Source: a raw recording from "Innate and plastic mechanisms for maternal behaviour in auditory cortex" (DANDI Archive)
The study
The authors image calcium in excitatory or inhibitory neurons of the auditory cortex of female mice, before and during co-housing with a mother and litter, while playing pure tones, recorded pup distress calls, or calls morphed in tempo. They ask how much of the cortex's sensitivity to pup calls is innate and how experience and oxytocin shape it.

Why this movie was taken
It is a baseline recording from a pup-naive virgin female (C57BL/6), before co-housing. In vivo two-photon imaging of a calcium indicator (type not recorded) in excitatory neurons; a cell brightens as calcium rises with firing. Prototypical pup calls, with the most common interval between syllables, were played (file label: 51f, p26, j62); sound times are not stored. One grey panel, 232 frames about 0.26 s apart, 0 to 59.14 s, excerpted from raw frames 521-754 of 1220. Centred running mean of 3 frames (0.8 s), so fast changes are blurred; slight spatial smoothing; fixed contrast, gamma 0.7; enlarged 1.5-fold. No motion or bleaching correction, so shifts of the whole image or of focus can alter brightness. Scale not recorded; the picture may be rotated or mirrored. It may be uneventful.

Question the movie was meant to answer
Do excitatory neurons change in brightness while prototypical pup calls are played, and if so which cells, when and for how long?

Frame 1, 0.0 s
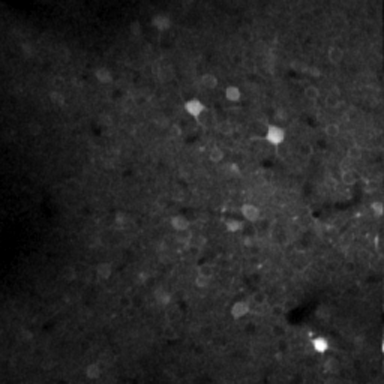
Excitatory neurons of a virgin mouse's auditory cortex are seen here in an optical section, probably through layer 2/3. These cells receive sound-driven input from the thalamus and from one another, and local inhibition limits their firing. Spikes open voltage-gated calcium channels; the indicator binds the calcium that enters and brightens, then dims over roughly a second or more as pumps clear it. In other work, superficial auditory neurons fire sparsely, so a call may recruit only a few cells, and unreliably. The experiment probes which neurons a pup's distress call recruits before the female has any experience of pups.

At this moment most neurons look quiet: many somata are faint rings, with indicator in the cytoplasm and little in the nucleus, amid a dim neuropil of dendrites and axons. A few somata are far brighter and filled through the nucleus, two with proximal dendrites visible. They could be firing, but filled nuclei more often mark heavy indicator expression or chronically raised calcium, and one frame cannot decide. The dark gaps and branching bands among the cells are probably blood vessels, which hold no indicator. This frame is therefore a reference: activity will show as a soma rising above its own level and decaying while its neighbours hold steady.

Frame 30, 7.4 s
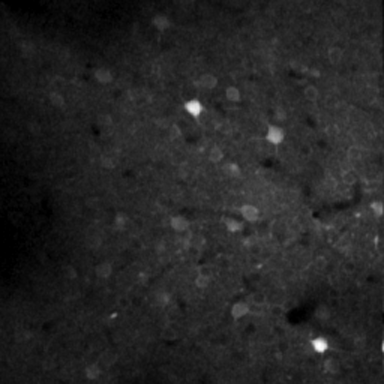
One of the filled neurons, the one nearer the upper border of the field, fires two bursts. By 0.8 to 1.3 s its soma has doubled in brightness and calcium has lit dendrites radiating far from it, while most neighbours do not rise with it, so a focus shift is unlikely. Backpropagating spikes probably opened calcium channels along the dendrites, which fade almost to background by 2.6 s. The soma falls by about a third, then jumps again near 5.1 s with a fainter return of the same branches: a weaker second burst. This is why it is still well above its starting level at 7.4 s. Thin dendrites have more membrane per volume and clear calcium faster than the soma. This filled cell is therefore responsive, not merely a heavy expresser.

The brightest neuron, beside the large vessel, brightens at 2.3 to 2.8 s and lights thin processes until about 3.6 s, probably a burst of its own. The neuron at the edge of the field near the branching vessel doubles between 1.0 and 1.8 s and then fades. The other filled neuron and the small round neuron dim, probably recovering from earlier activity. A tiny spot flares at 6.1 s and weakens by 7.4 s, possibly a neurite. Activity is sparse, and without sound times it cannot be tied to the calls.

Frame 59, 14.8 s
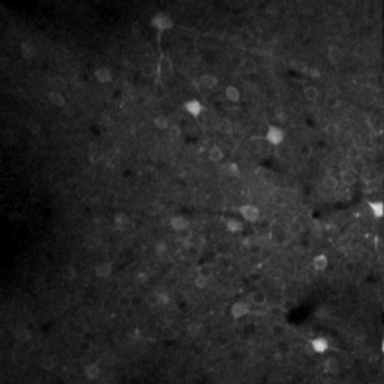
Several neurons become active nearly together at the end of this interval, after a quiet stretch. A ring-shaped neuron above the large vessel brightens faintly at 8.2 to 8.7 s, is back in the background by 10.0 s, then rises again at 13.6 s and further by 14.8 s. Its dark nucleus shows that a cell with nucleus-excluded indicator can respond too. Between 14.3 and 14.8 s the neuron at the edge of the field near the branching vessel brightens strongly, and a dim neuron at the opposite upper border lights long dendrites, probably through backpropagating spikes. A faint neuron beside that cell had already shown a curved process near 12.5 s, and the small round neuron brightened briefly near 13.6 s.

Such scattered cells firing within about two seconds suggest shared input, either a call or a spontaneous network event. Faint rings elsewhere also sharpen, so a small focus shift may contribute, but it would not explain such selective rises. Meanwhile the neuron that burst earlier dims, apart from a small rise near 12 s, and the brightest neuron loses about two-fifths of its brightness, consistent with prolonged calcium clearance. The tiny flaring spot is gone by 8.7 s.

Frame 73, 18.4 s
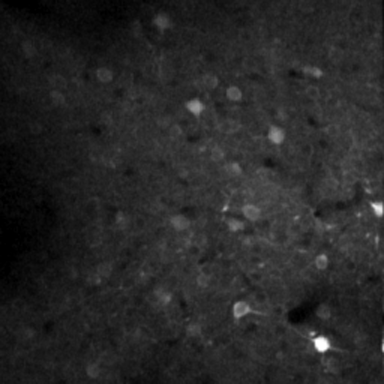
The brightest neuron, beside the large vessel, now fires what is probably a strong burst. Its soma brightens by 15.4 s, and by 16.1 s calcium has lit several dendrites, one running past the vessel and others away from it, while most neighbours stay steady. The dendrites fade from 16.6 s and are nearly gone by 18.4 s, but the soma stays saturated, the same fast dendritic and slow somatic recovery seen in the first burst. This cell can therefore still respond from an already bright state.

The faint neuron beside the upper-border cell probably fires at almost the same moment: its soma brightens by more than half between 15.6 and 16.6 s and lights its curved process along its length, as it did near 12.5 s. The upper-border neuron's own dendrites fade meanwhile, and the edge neuron remains bright.

The neuron across the vessel from the brightest cell follows: its cytoplasm and the dendrite facing the vessel brighten at 17.9 s and further by 18.4 s. The roughly two-second lag argues against one brief shared input to both. At 18.4 s the tissue has shifted slightly and many faint rings have blurred, so the new bright specks near the paired somata and beside the bursting cell may partly reflect refocusing.

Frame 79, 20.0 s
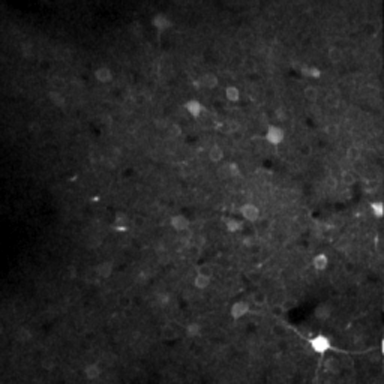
The brightest neuron probably fires again about four seconds after its last burst. From 19.5 s its dendrites brighten, and by 20.0 s three are lit: one running along the vessel, one reaching the field edge and one descending. Its soma is saturated and cannot show the rise.

The tissue is also refocusing: many faint rings sharpen and the specks beside the paired somata fade, so some of this dendritic gain may be movement. The neuron across the vessel dims from about 18.9 s as the plane returns, so its earlier rise, which I read as firing, may have been partly a focus change.

Far from these cells, three small spots on one diagonal line appear at 18.9 s, peak around 19.2 to 19.7 s and weaken slightly by 20.0 s. They are probably stretches of one active neurite weaving through the plane, though refocusing could have exposed them. The ring-shaped neuron above the vessel brightens modestly while sharpening, so its firing is uncertain.

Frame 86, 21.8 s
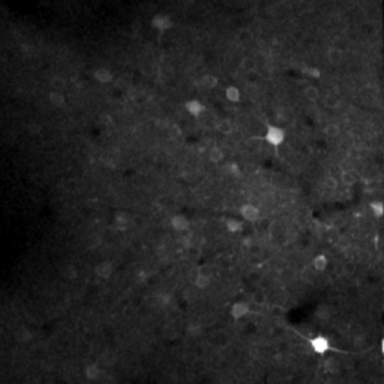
The second filled neuron, quiet and slowly dimming since the start, now fires its first clear burst. Its soma begins to brighten by 20.2 s and nearly doubles by 20.7 to 21.0 s, and calcium lights its dendrites almost at once. By 20.5 s thin branches extend well beyond the soma on several sides, one passing a small vessel, while neighbouring rings hold steady, so a focus change is unlikely. The far branches fade from about 21.0 s and are almost gone by 21.8 s, whereas the soma remains raised: the same fast dendritic and slow somatic recovery, now in another cell. The first burster, close by, stays dim, so the two filled cells are not firing as one. The small round neuron nearby rises by about half over the same two seconds, peaking at 21.2 s.

The brightest neuron's dendrites were already lit at 20.0 s and now fade, supporting a burst there. The two onsets lie within about a second, so shared drive is possible, but this filled cell stayed quiet during the brightest neuron's burst near 16 s, so the coupling is not fixed.

The three aligned spots fade together by about 21.2 s while nearby somata remain visible, which favours calcium clearing from one neurite over refocusing.

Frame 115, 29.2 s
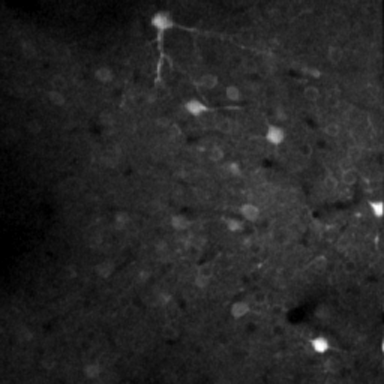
Activity passes through a succession of neurons here. The first burster, the neuron between the upper-border cell and the filled neuron, doubles in brightness between 22.0 and 22.8 s, relighting the dendrites of its opening bursts. The ring-shaped neuron above the large vessel brightens in the same half second, to its highest level so far at 22.5 s, then fades over three seconds. The close onset suggests shared input. By 25.6 s the filled neuron bursts again, about five seconds after its last burst, and its far branches fade by 26.6 s. Two short neurites near the upper border flare at 26.4 s and dim by 27.9 s.

By 27.9 s the upper-border neuron has lit branching dendrites, probably through backpropagating spikes. Its soma peaks near 28.7 s, about four times its resting level, and is only slightly dimmer at 29.2 s while the finest branches fade, consistent with slower somatic calcium or continued firing. The neuron between lights a different, long process from about 27.1 s, with its soma tapering toward it but rising little, so a small focus shift may have exposed a new branch.

The edge neuron brightens strongly from 28.4 s. It and the upper-border cell were also active together near 14.8 s, which hints at shared input, possibly a call, though two coincidences prove little.

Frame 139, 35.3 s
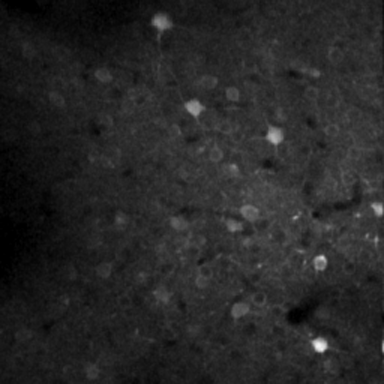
The upper-border and edge neurons fire together again. Both had begun to dim, but from about 31.0 s both somata climb once more, peaking near 31.5 s, and the upper-border cell's descending dendrite relights with them. This third near-joint activation strengthens the case for shared input, though it cannot say whether a call supplied it. The second burst, not just slow clearance, keeps the upper-border cell bright; its soma then falls by about two-fifths by 35.3 s and the edge neuron dims by half.

The ring-shaped neuron above the large vessel fires in two steps. It is barely visible until 32.5 s, brightens by 33.3 s, slips back by 34.3 s, then rises steeply by 35.3 s to near its level at 22.5 s, its nucleus still darker than its cytoplasm. Bright specks appear around it at the same moment, probably stretches of its own or neighbouring active neurites crossing the plane. Some faint rings sharpen or vanish then, so a small focus shift may expose some specks, but the soma's rise far exceeds its neighbours'.

The neuron between loses its long process by 30.2 s; its soma dims, then starts to rise at 35.3 s, in step with the ring-shaped cell, as it did near 22 s. The two short neurites that flared at 26.4 s flare again at 32.0 s and are almost gone a second later, so they probably belong to one intermittently active cell.

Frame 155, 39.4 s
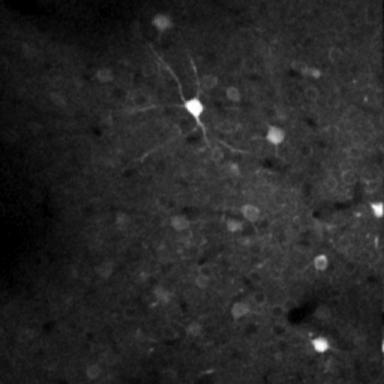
The neuron between the upper-border cell and the filled neuron now fires two strong bursts about three seconds apart. By 36.1 s its soma is far brighter and calcium has lit at least five dendrites. They are mostly gone by 37.4 s while the soma declines slowly, losing about a third in two seconds, and at 39.4 s nearly the same branches relight. Neighbouring somata hold steady, so backpropagating spikes explain this better than refocusing, and the cell plainly recovers fast enough to fire again.

The brightest neuron also lights processes along the vessel and toward the field edge at 36.1 s, and its soma climbs until about 37.4 s, but it does not respond at 39.4 s. Shared drive could explain the first event, yet the pairing again is not fixed.

The edge neuron brightens from 37.6 s, alongside a short process by the branching vessel, and stays bright, this time without the upper-border cell. The filled neuron fires weakly between its neighbour's bursts, its soma up by about a third at 38.1 to 38.7 s with a faint descending dendrite. The ring-shaped neuron peaks near 35.6 s, dims to a low at 38.4 s and regains brightness by 39.4 s, so both of its rises begin within half a second of the neuron between's bursts. Shared input could link them; the plane also moves near 36 s, so focus may add to the match. The specks around it vanished by 36.1 s while its soma stayed bright, fitting fast neurite clearance or refocusing.

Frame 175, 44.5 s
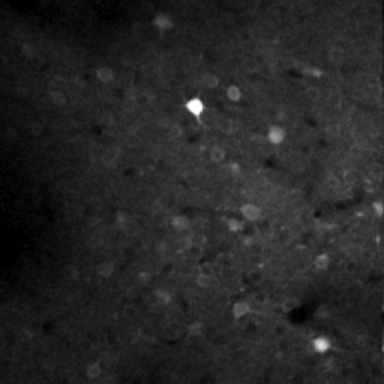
The neuron between the upper-border and filled cells probably fires again, more weakly, while other recently active neurons recover. Its dendrites stay lit until 40.2 s, fade markedly by 41.2 s, then return at 42.2 to 42.8 s, with one upper branch clear and the others faint, before being lost beyond short stumps at 44.5 s. A tissue shift at 42.0 s could hide branches briefly, but they are also brighter at 42.8 s than before the shift, favouring a smaller third burst. Its largely saturated soma shows only a small rise.

The ring-shaped neuron follows the same course: it peaks near 39.9 s, falls by almost half by 41.7 s, rises again to 43.0 s and then dims. These two cells have now brightened together repeatedly, which hints at shared input. The small round neuron brightens by about a quarter near 43 s. The edge neuron only dims over the five seconds, suggesting that its firing has slowed and calcium is being cleared. The brightest neuron also looks less saturated by 44.5 s, though a focus change may contribute, since some faint rings sharpen then.

Thin neurites above the branching vessel and near the adjacent field edge appear around 42.0 to 42.8 s and fade by 43.8 s. They could be active processes of cells outside the plane, or branches exposed by the shift.

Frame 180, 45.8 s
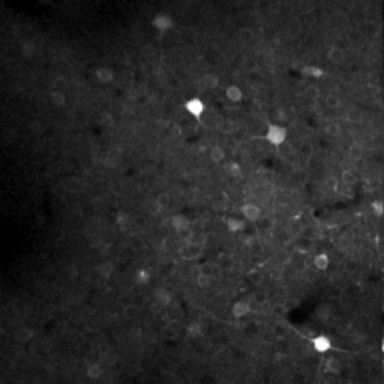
At least three neurons join in a rapid wave of firing, the broadest near-synchrony so far. The brightest neuron leads: its soma, which had dropped out of saturation, brightens from about 45.1 s. By 45.3 s calcium lights the dendrites along the vessel and toward the field edge, and they stay lit at 45.8 s. The filled neuron follows, its dendrites emerging at 45.6 s and at least three clear by 45.8 s, while the ring-shaped neuron climbs over the same half second with its nucleus still dark. A spot far from them, perhaps a small soma or neurite, also flares at 45.8 s.

Such close onsets suggest shared input, either a call or a spontaneous network event; temporal averaging blurs their order, so one cell need not drive another. The neuron between the upper-border and filled cells loses its finer stumps and the edge neuron stays steady, so recruitment is selective. Some faint rings sharpen by 45.8 s, so refocusing may add to the upper-border neuron's thin process and the new neurite specks.

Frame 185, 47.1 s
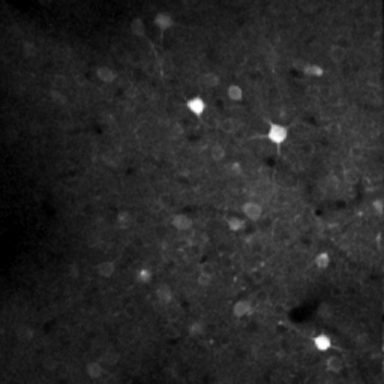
The filled neuron completes the strongest part of its burst, while the brightest neuron, which led the wave, is already recovering. The filled neuron's soma climbs until about 46.3 to 46.6 s. Calcium lights several dendrites, including a forked one and a long one running past the small vessel toward the paired somata, probably carried by backpropagating spikes. By 47.1 s the far branches are fading but the soma remains high, the same compartment difference as in its earlier bursts. The brightest neuron's long dendrite along the vessel fades from about 46.3 s, and the ring-shaped neuron peaks with the filled cell and then loses about a quarter of its brightness by 47.1 s.

The faint neuron beside the upper-border cell, last clear near 16 s, brightens again from 46.8 s, and its curved process reappears along the same path by 47.1 s. It may be a late recruit, but the neurite specks and some faint rings soften as the tissue shifts slightly, so refocusing could have exposed it. The spot that flared at 45.8 s brightens further to 46.3 s and is still more than twice its resting level at 47.1 s, which favours a small soma over a fast-clearing neurite.

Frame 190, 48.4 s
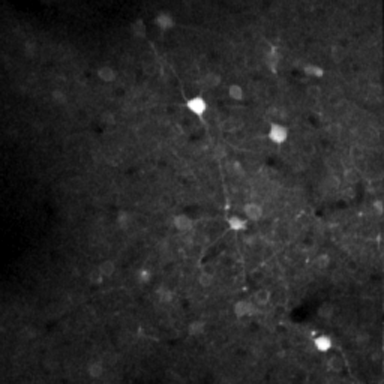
The smaller of the paired neurons probably fires for the first time in this recording, and the neuron between the upper-border and filled cells follows. From 47.9 s the paired cell's soma brightens while its partner stays steady, and calcium lights a long ascending process and at least two descending dendrites, strongest by 48.4 s. The neuron between, its soma saturated, regains dendrites from 48.1 s, three by 48.4 s. The ascending process nearly meets one of them, so its owner is uncertain; near-alignment shows no synapse.

The plane also shifts: a new ring appears near the large vessel, and the brightest neuron's process emerges along a different path. Refocusing may therefore reveal some branches and help dim the ring-shaped neuron. An elongated faint cell near the upper border brightens by about half from 48.1 s, through activity or exposure. The filled neuron loses its dendrites as its soma declines slowly, as after earlier bursts.

The faint neuron beside the upper-border cell brightens again, and its curved process now lies beside an upper branch of the neuron between. The two meet close to the faint soma but part lower down, so two cells probably contribute, as expected from the process's appearance near 16 s without any branch from the neuron between.

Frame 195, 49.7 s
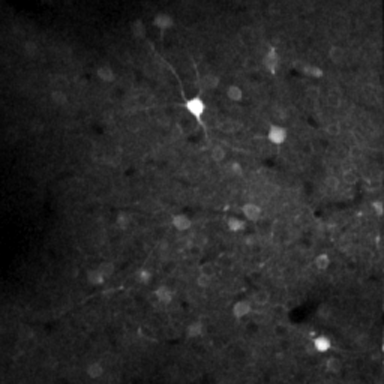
The neuron between the upper-border and filled cells carries on with its burst while the smaller paired neuron recovers. The former's dendrites strengthen until about 49.2 to 49.4 s, with two ascending branches, a lateral one and a thick descending one. They remain visible at 49.7 s, so its firing probably continued beyond the paired cell's event. One ascending branch ends close to the faint neuron beside the upper-border cell, whose own curved process fades as that branch strengthens; the faint soma stays raised, so it was probably active too.

The paired cell's long processes almost vanish by 48.6 s and its soma dims by 48.9 s. Because its ascending process disappears as the other neuron's branches brighten, it probably belonged to the paired cell. So abrupt a loss, faster than the filled neuron's dendritic decay, suggests that the plane moved as well as calcium clearing. The brightest neuron's process changing path and the ring by the large vessel fading support such movement, which may also have exposed the long neurite far from these somata and the small soma that brightens beside it, and sharpened the ring-shaped neuron. The elongated cell near the upper border reaches nearly twice its earlier brightness by 48.6 s and holds it to 49.7 s, with short processes at its ends. It may be another active neuron, though it appeared during the shift.

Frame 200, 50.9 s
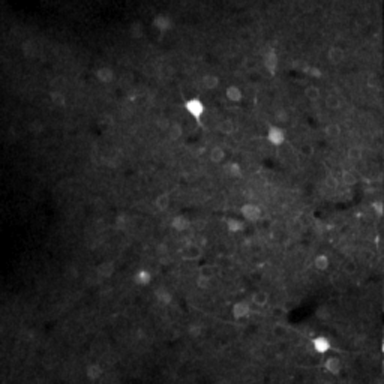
The neuron between the upper-border and filled cells ends its burst. Its long dendrites are still lit at 49.9 s, fade sharply at 50.2 s and are reduced to short stumps by 50.4 s, while its soma stays saturated. Calcium clearing from thin branches fits, but the long neurite far away fades over the same half second, so movement of the plane probably hastens both losses.

The plane moves further by 50.9 s: many ring-shaped somata sharpen, a new ring emerges near the paired cells, and the cell below the brightest neuron becomes clearer. The brightest neuron's process along the vessel lengthens from about 50.4 s, and by 50.9 s it reaches well past the vessel. Its soma, no longer fully saturated, also brightens by about an eighth, so a weak burst is possible, but refocusing could account for both. The ring-shaped neuron rises briefly to 50.2 s and then dims.

The small soma beyond the paired cells that first flared at 45.8 s brightens again, from half its earlier peak at 50.2 s to nearly that peak by 50.9 s, while the small soma beside the long neurite dims. A second rise makes activity plausible, though a depth change could also bring it into focus.

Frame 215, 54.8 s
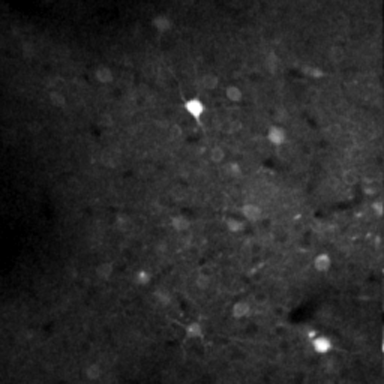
The brightest neuron probably bursts first here: between 52.0 and 52.7 s its soma brightens by more than a quarter while its dendrites along the vessel and toward the field edge light, then both fade by 53.8 s. Its soma's rise with its branches favours firing over refocusing alone. A compact spot beside the soma grows afterward; this may be a neurite or a small neighbouring cell. The small soma beyond the paired cells peaks at 51.5 s, decays over two seconds and rises slightly again near 54.5 s, a time course that suits calcium.

The ring-shaped neuron above the large vessel probably fires again, and a previously faint neuron, well away from the vessel below the paired cells, may join it. The ring-shaped cell dims until about 53.0 s, then climbs by 54.3 s and strongly by 54.8 s, its rim brighter than its nucleus, as in earlier rises. The other soma emerges at 51.7 s, almost disappears by 52.7 s, then brightens from 53.5 s with several dendrites radiating from it by 54.8 s. Their near-coincidence hints at shared input.

The plane is also moving: many faint rings blur, so the new cell may be partly exposed by depth. The neuron between the upper-border and filled cells shows a lateral process around 51.7 to 52.2 s, then an ascending one at 53.5 s, a swap that favours movement over bursts.

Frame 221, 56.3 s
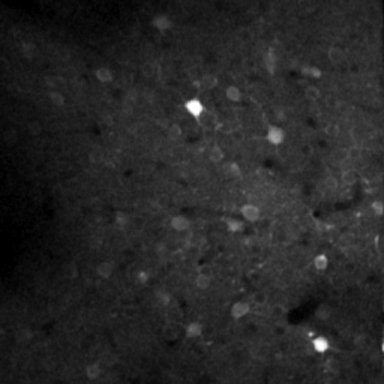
The neuron below the paired cells recovers from its probable burst while the ring-shaped neuron above the large vessel holds its calcium high. The recovering cell's dendrites are still lit at 55.0 s, thin out by 55.6 s and are essentially gone by 56.3 s, whereas its soma dims only modestly. This is the fast-dendrite, slow-soma pattern of earlier bursts. It supports real firing, but does not prove it, because the plane moves over the same second.

Several faint rings sharpen, one emerges beside the large vessel, and the neuron between the upper-border and filled cells loses its ascending process while its soma stays saturated. The ring-shaped neuron narrows and its dark nucleus becomes distinct, probably because a different level of the cell is now in section; its bright rim is compatible with sustained calcium. The specks near the branching vessel and the aligned pair below it fade by about 55.6 s, through clearance, refocusing or both. The filled neuron's short processes emerge without a clear somatic jump, so I would not call a new burst.

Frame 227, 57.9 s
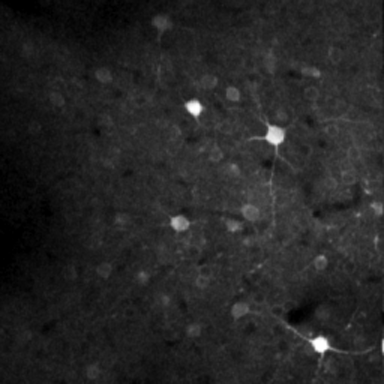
A neuron near the paired cells, with no burst in my earlier notes, fires first; the filled neuron and the brightest neuron then fire together about a second later. The first soma brightens at 56.6 s and more than triples by 57.1 s. By 56.8 to 57.1 s calcium lights several dendrites, one curving far away, and its cytoplasm outshines its nucleus, as expected when calcium enters at the membrane. Its branches fade by 57.9 s while the soma stays raised.

The filled neuron, slightly dimmer by 57.1 s, jumps at 57.6 s and lights side branches and a long descending dendrite, stronger still at 57.9 s. The brightest neuron's dendrites emerge in the same frame. Steady neighbours make refocusing a poor explanation. Their onsets also fell within a second of each other near 20 and 45 s, so shared drive, a call or a spontaneous event, is possible. But both cells fire often, and several of their bursts were unpaired, so chance remains a real alternative; averaging hides any leader.

The upper-border neuron also shows a thin descending dendrite with little somatic rise, so weak recruitment or refocusing is possible. The ring-shaped neuron is dimmer than at 56.3 s, probably clearing calcium, with some focus shift.

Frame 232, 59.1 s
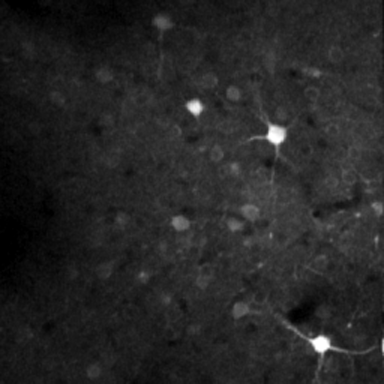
The filled neuron and the brightest neuron both keep firing, or at least keep their calcium high, to the end of the recording. The filled soma pauses near 58.4 s and then climbs to its highest level at 58.9 to 59.1 s, so it has not begun to recover. Its far descending dendrite fades from 58.4 s and one side branch is faint by 58.6 s, but the thicker proximal dendrites and an ascending pair stay lit. Since the soma is still rising, movement of the plane explains the lost branches at least as well as calcium clearance. The brightest neuron's three dendrites are still strong at 59.1 s, so it probably continued firing. The neuron that fired at 56.6 s has lost its branches and dims slowly.

The ring-shaped neuron fades steadily, losing more than a third between 57.9 and 59.1 s, as in its earlier decays. A different neurite emerges beside it only at 59.1 s, a sign that the plane is moving as well. The upper-border neuron's soma rises by about a quarter with its descending dendrite, which could be weak firing or refocusing.

The recording thus ends with a small group of cells repeatedly active, sometimes together. Without sound times, whether pup calls drove them remains open.

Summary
Sound-driven and local inputs make excitatory neurons spike. Calcium enters, the indicator brightens, and clearance dims it over seconds. Most neurons here stay quiet, while a small group fires repeatedly. The neuron between the upper-border and filled cells opens the recording with bursts at 1 and 5 s, fires again near 22 s, strongly near 36, 39 and 48 s and weakly near 42 s; its soma stays high for many seconds and is still above its starting level at 59.1 s. The filled neuron bursts near 20, 25 and 46 s and from 57.6 s, with a weak event near 38 s. The brightest neuron, beside the large vessel, bursts near 3, 16, 20, 36 and 45 s, probably 52 s, and from 57.6 s. The ring-shaped neuron rises near 14, 22, 33–35, 39, 43, 46, 50 and 54 s. The edge neuron is active near 1, 15, 29, 31 and 38 s, joined by the upper-border neuron near 15, 28 and 31 s. Cells near and including the paired neurons join around 48, 54 and 56.6 s, the second less surely. In strong bursts calcium spreads into dendrites, probably with backpropagating spikes, and thin branches recover before the soma. Movement of the plane, largest near 46–50 and 55 s, makes several weaker events uncertain.

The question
The movie answers this partly. Some excitatory neurons clearly brighten during the recording: about a dozen show probable events, most convincingly the neuron between (1, 36 and 39 s), the filled neuron (20.2, 25.3, 45.8 and 57.6 s), the brightest neuron (15.4 and 57.6 s), the upper-border and edge neurons (28–31 s) and one neuron near the pair (56.6 s). Dendritic calcium usually lasts one to two seconds, sometimes longer; somatic calcium lasts several seconds or more. Most visible neurons show no clear change, although weak or single-spike responses could be missed; sparse firing is usual in awake rat auditory cortex, where a sound strongly drives under 5% of neurons at any instant (PMC2214813). The movie cannot say whether pup calls caused any event, because sound times are not stored and no silent control is shown. In two other recordings of this same field, one with pure tones and one with mixed pup calls, the neuron between, the filled, brightest and upper-border neurons also burst. Their activity here is therefore not evidence of selectivity for prototypical pup calls.

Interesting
1. Some pairs brighten together: the upper-border and edge neurons near 15, 28 and 31 s, and the ring-shaped neuron and the neuron between near 22, 35, 39 and 42 s, both somewhat more often than expected by chance in this minute. The filled and brightest neurons pair near 20, 45 and 57.6 s, but not more often than chance. None of these pairings recurs in the two other recordings of the field, and many pairs could be compared, so a transient shared input is possible but confidence is low. Shared movement of the plane could also help. Test with aligned sound times, many trials, silent blocks, motion correction and shuffled correlations.

2. The most active cells include those with filled nuclei and bright baselines. The brightest and filled somata are lower at 44.5 s than at 0.0 s, so calcium or focus, as well as expression, sets their level. They may be naturally active cells, or heavy indicator may alter their physiology; nucleus-filled neurons showed abnormal spontaneous calcium activity in mouse somatosensory cortex (PMC9699699). Confidence is low. Test with a static structural marker, lower expression and cell-attached recording.

3. The soma of the neuron between stays bright from 39 s to about 57 s, long after each set of dendrites fades. After its burst at 36 s it lost about a third of its brightness in two seconds, so slow clearance alone would hardly hold it up that long; repeated or continued firing is likelier, with saturation hiding the steps. The compartment difference is fairly certain, its cause is not. Test with faster, unsaturated imaging, nucleus-excluded indicator and simultaneous electrophysiology.

